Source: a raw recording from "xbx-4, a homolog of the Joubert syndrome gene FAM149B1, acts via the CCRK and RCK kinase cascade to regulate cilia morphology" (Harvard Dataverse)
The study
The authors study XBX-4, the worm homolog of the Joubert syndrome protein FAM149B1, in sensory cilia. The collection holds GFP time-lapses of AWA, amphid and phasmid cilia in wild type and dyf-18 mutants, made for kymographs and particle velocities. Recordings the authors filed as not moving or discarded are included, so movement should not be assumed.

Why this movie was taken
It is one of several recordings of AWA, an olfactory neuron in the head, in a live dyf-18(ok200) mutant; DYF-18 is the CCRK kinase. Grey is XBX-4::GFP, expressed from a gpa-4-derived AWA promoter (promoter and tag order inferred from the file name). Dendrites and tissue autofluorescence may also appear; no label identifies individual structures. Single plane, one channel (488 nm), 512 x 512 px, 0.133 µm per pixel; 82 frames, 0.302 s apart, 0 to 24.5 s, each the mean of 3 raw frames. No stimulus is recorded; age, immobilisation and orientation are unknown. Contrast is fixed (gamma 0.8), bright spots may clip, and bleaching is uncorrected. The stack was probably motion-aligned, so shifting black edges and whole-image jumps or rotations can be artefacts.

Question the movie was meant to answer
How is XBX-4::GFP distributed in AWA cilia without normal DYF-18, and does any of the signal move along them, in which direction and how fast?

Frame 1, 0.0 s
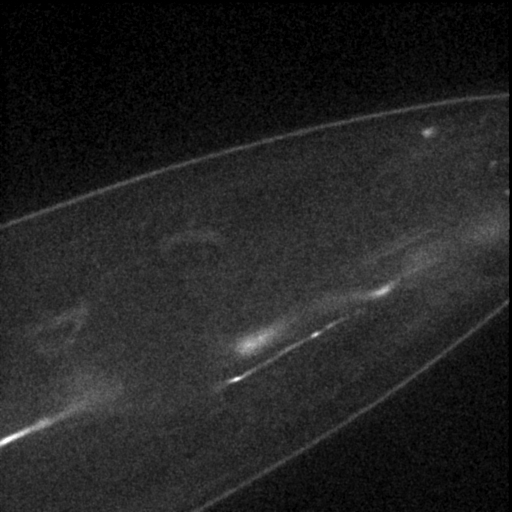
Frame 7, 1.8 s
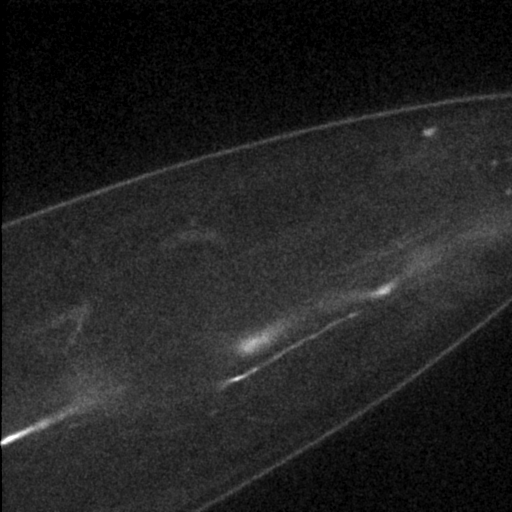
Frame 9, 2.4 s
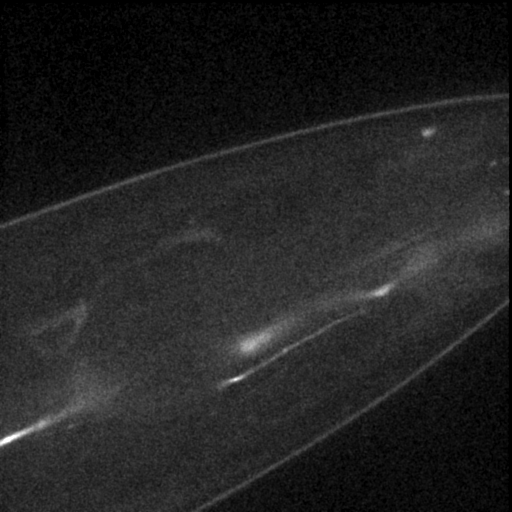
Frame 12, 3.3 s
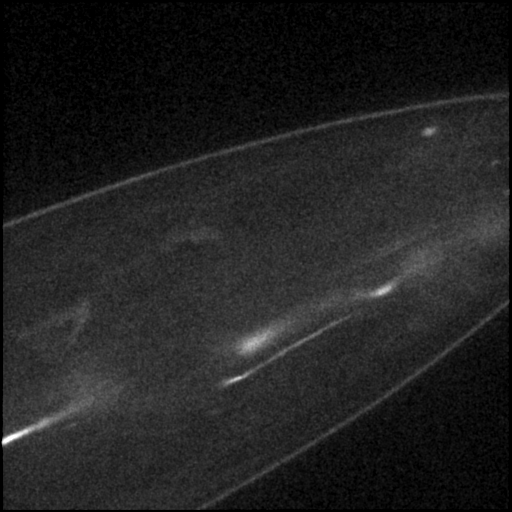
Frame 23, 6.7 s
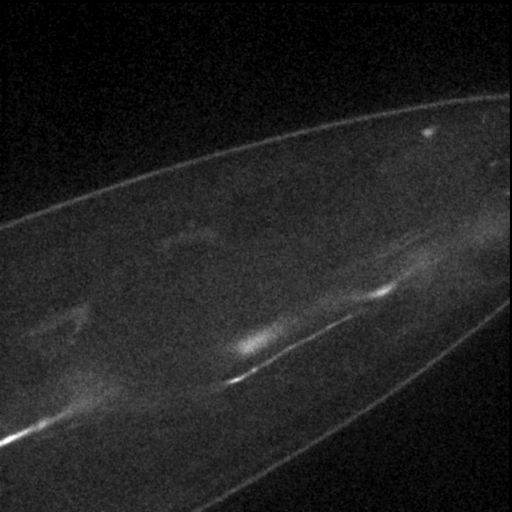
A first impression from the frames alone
The supposed cilium lies far behind the nose, so it may be a dendrite segment or a displaced cilium. Seen: the nose-facing end of the process lies roughly 20 µm short of the image edge, where the head is still about 27 µm wide (my rough estimates from the contact sheets and the stated pixel size). The nose is therefore farther still, and the presumed base is at least about 40 µm behind it. Established: AWA dendrites normally end close to the nose and their cilia lie there. Inference: the trafficking could be dendritic delivery toward the cilium, which would help explain the high speed and lack of returns. Otherwise the dendrite stops short, or an overlong cilium has grown backward, in which case nose-directed packets would be retrograde. Each option changes what the movie says about IFT.

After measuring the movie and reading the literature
Mutant worm: ciliary protein traffic far behind nose
In one dyf-18 mutant worm, all four groups of packets that could be followed along a thin process at least 23 to 45 µm behind the nose moved towards the nose; the process may be a misplaced cilium or a piece of dendrite, and no marker decides which.

The identity of this process is untested: no transition-zone or membrane marker and no z-stack exist for these movies. What is seen is position and movement in one animal.

The first reader's location is right. The sharp XBX-4::GFP process begins 23 µm behind the image edge and its pool lies 42 µm behind it; both are lower bounds. But wild-type AWA dendrites also run through this region, so location alone does not make it a displaced cilium.

Four of four packet groups move towards the nose. The velocity scan beats a shuffled null and shows no reverse peak. Packets start near 0.8 µm/s at the pool and approach 3 µm/s, about two of the four visibly leaving it. The still pool excludes drift. Frame averaging would smear such packets by under 1 µm and cannot make the tracks, although a process tilted through the focal plane could exaggerate the slow, bright start.

One other mutant gives a useful comparison. In dyf-18_004 packets run towards the nose at about 0.66 µm/s, round a loop and back to a bulb, accelerating; past the bulb a tail carries packets away from the nose at about 1.8 µm/s. Tracks break at the bulb, so its continuity with the tail is inferred. The first reader argued that nose-directed packets in a backward cilium would be retrograde. That holds only if the pool is the tip, and the 004 tail shows outward traffic alone. Published retrograde trains also run slower, about 1.7 µm/s.

I favour a misplaced stretch of overgrown cilium with outward transport, through a fold or from a set-back base (about 50% together). Against it: none of five other movies shows 3 µm/s nose-directed packets, none shows a set-back base, and in 004 and 029 the mutant neuron reaches near the nose. Dendritic delivery is about 30%. Such transport is known and AWA dendritic branches are labelled in print. The process is narrower than wild-type dendrites, but width depends on focus and a thin branch would match too. Three thick dendrite-like processes gave no comparable tracks, although injected ones were recovered; jitter makes this weak. Retrograde traffic is about 15%.

Some local correlations came out zero or negative, mainly at noisy spots, and I set them aside.

The nearest paper opened, PMC9391949, already reports elongated cilia in dyf-18. What may be new is the far-back position with fast traffic, in one animal. The source paper could not be read, and its record lists velocities but not position.

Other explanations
1. Dendrite or dendritic branch with delivery towards the cilium, about 30%. For: this is where dendrites run; directed OCR-2 transport towards the cilium occurs in dendrites (PMC9300729); AWA dendritic branches are labelled in PMC9391949. Against: narrow width (weak, since a thin branch would also be narrow); about twice the 1.5 µm/s used in that paper's model; no comparable tracks in 3 of 3 thick dendrite-like processes scanned (wt_055, wt_086, 029), where injected tracks of 10 and 25 grey levels were recovered. Jitter, different contrast and the lack of a native dendritic positive make that negative weak.
2. Retrograde traffic in a backward cilium with its tip at the pool, about 15%. For: backward growth occurs in 004; trains leaving a tip could start slowly. Against: the 004 tail shows outward traffic, score 0.551, against 0.070 inward and null 0.101; no outward supply to the pool is seen in the main movie; published retrograde trains run about 1.7 µm/s and slow near the base (PMC5331336).
3. Alignment, drift or frame averaging, under 3%. Each frame averages 0.3 s, so a 3 µm/s packet smears by about 0.9 µm; this blurs but cannot create sparse tracks over 13 µm while the pool stays still. Single-plane projection can lower apparent speed and brighten the pool; it cannot reverse direction.
Remainder: unidentified.

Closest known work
Nearest opened: PMC9391949 (passages), same lab. Same: dyf-18 loss elongates cilia and DYF-18 shapes AWA cilia; dendritic branches are marked in the legend. Left as new: only the far-back position and the fast nose-directed XBX-4 packets in one animal, and the source paper could not be checked for these.
PMC11593760 (passages): ectopic AWA branches from the periciliary membrane after IFT loss; different genotype and cargo.
PMC9300729 (passages): OCR-2 in phasmid dendrites and cilia; model dendritic speed 1.5 µm/s.
PMC5331336 (passages): wild-type retrograde IFT about 1.7 µm/s.
PMC11217292 (passages): aberrant neurites with hyperactive OSM-3.
PMC13126320 (passages): xbx-4 behaviour.
PMC8544517 (search result only): dig-1 dendrite extension defects.
Maurya et al. 2019 (CCRK/MAK), cited in PMC9391949, was not read; one guessed id failed.

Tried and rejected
Nose position from head width: rejected, heads vary too much. Kymographs of the left process, blurred central process, behind the pool and beyond the sharp end: nothing moving seen, limited by defocus. 029 and 033 processes: whole-image jitter; scan peaks in both directions or at the range edge, some above the shuffled null, so not read as transport. wt_055 and wt_086: likewise, with wt_055 peaking at the edge (+5.0 in a check, -4.0). 
Contrary local values: main movie -0.52 µm/s at 10.3 µm (r=0.36); 004 zero lag at 9.4 µm and -1.44 µm/s at 22.2 µm by the bulb (r=0.19). These are treated as correlation failures, which is a judgement. The 004 path used the first 140 of 278 frames. A check failed and was rerun as a check.

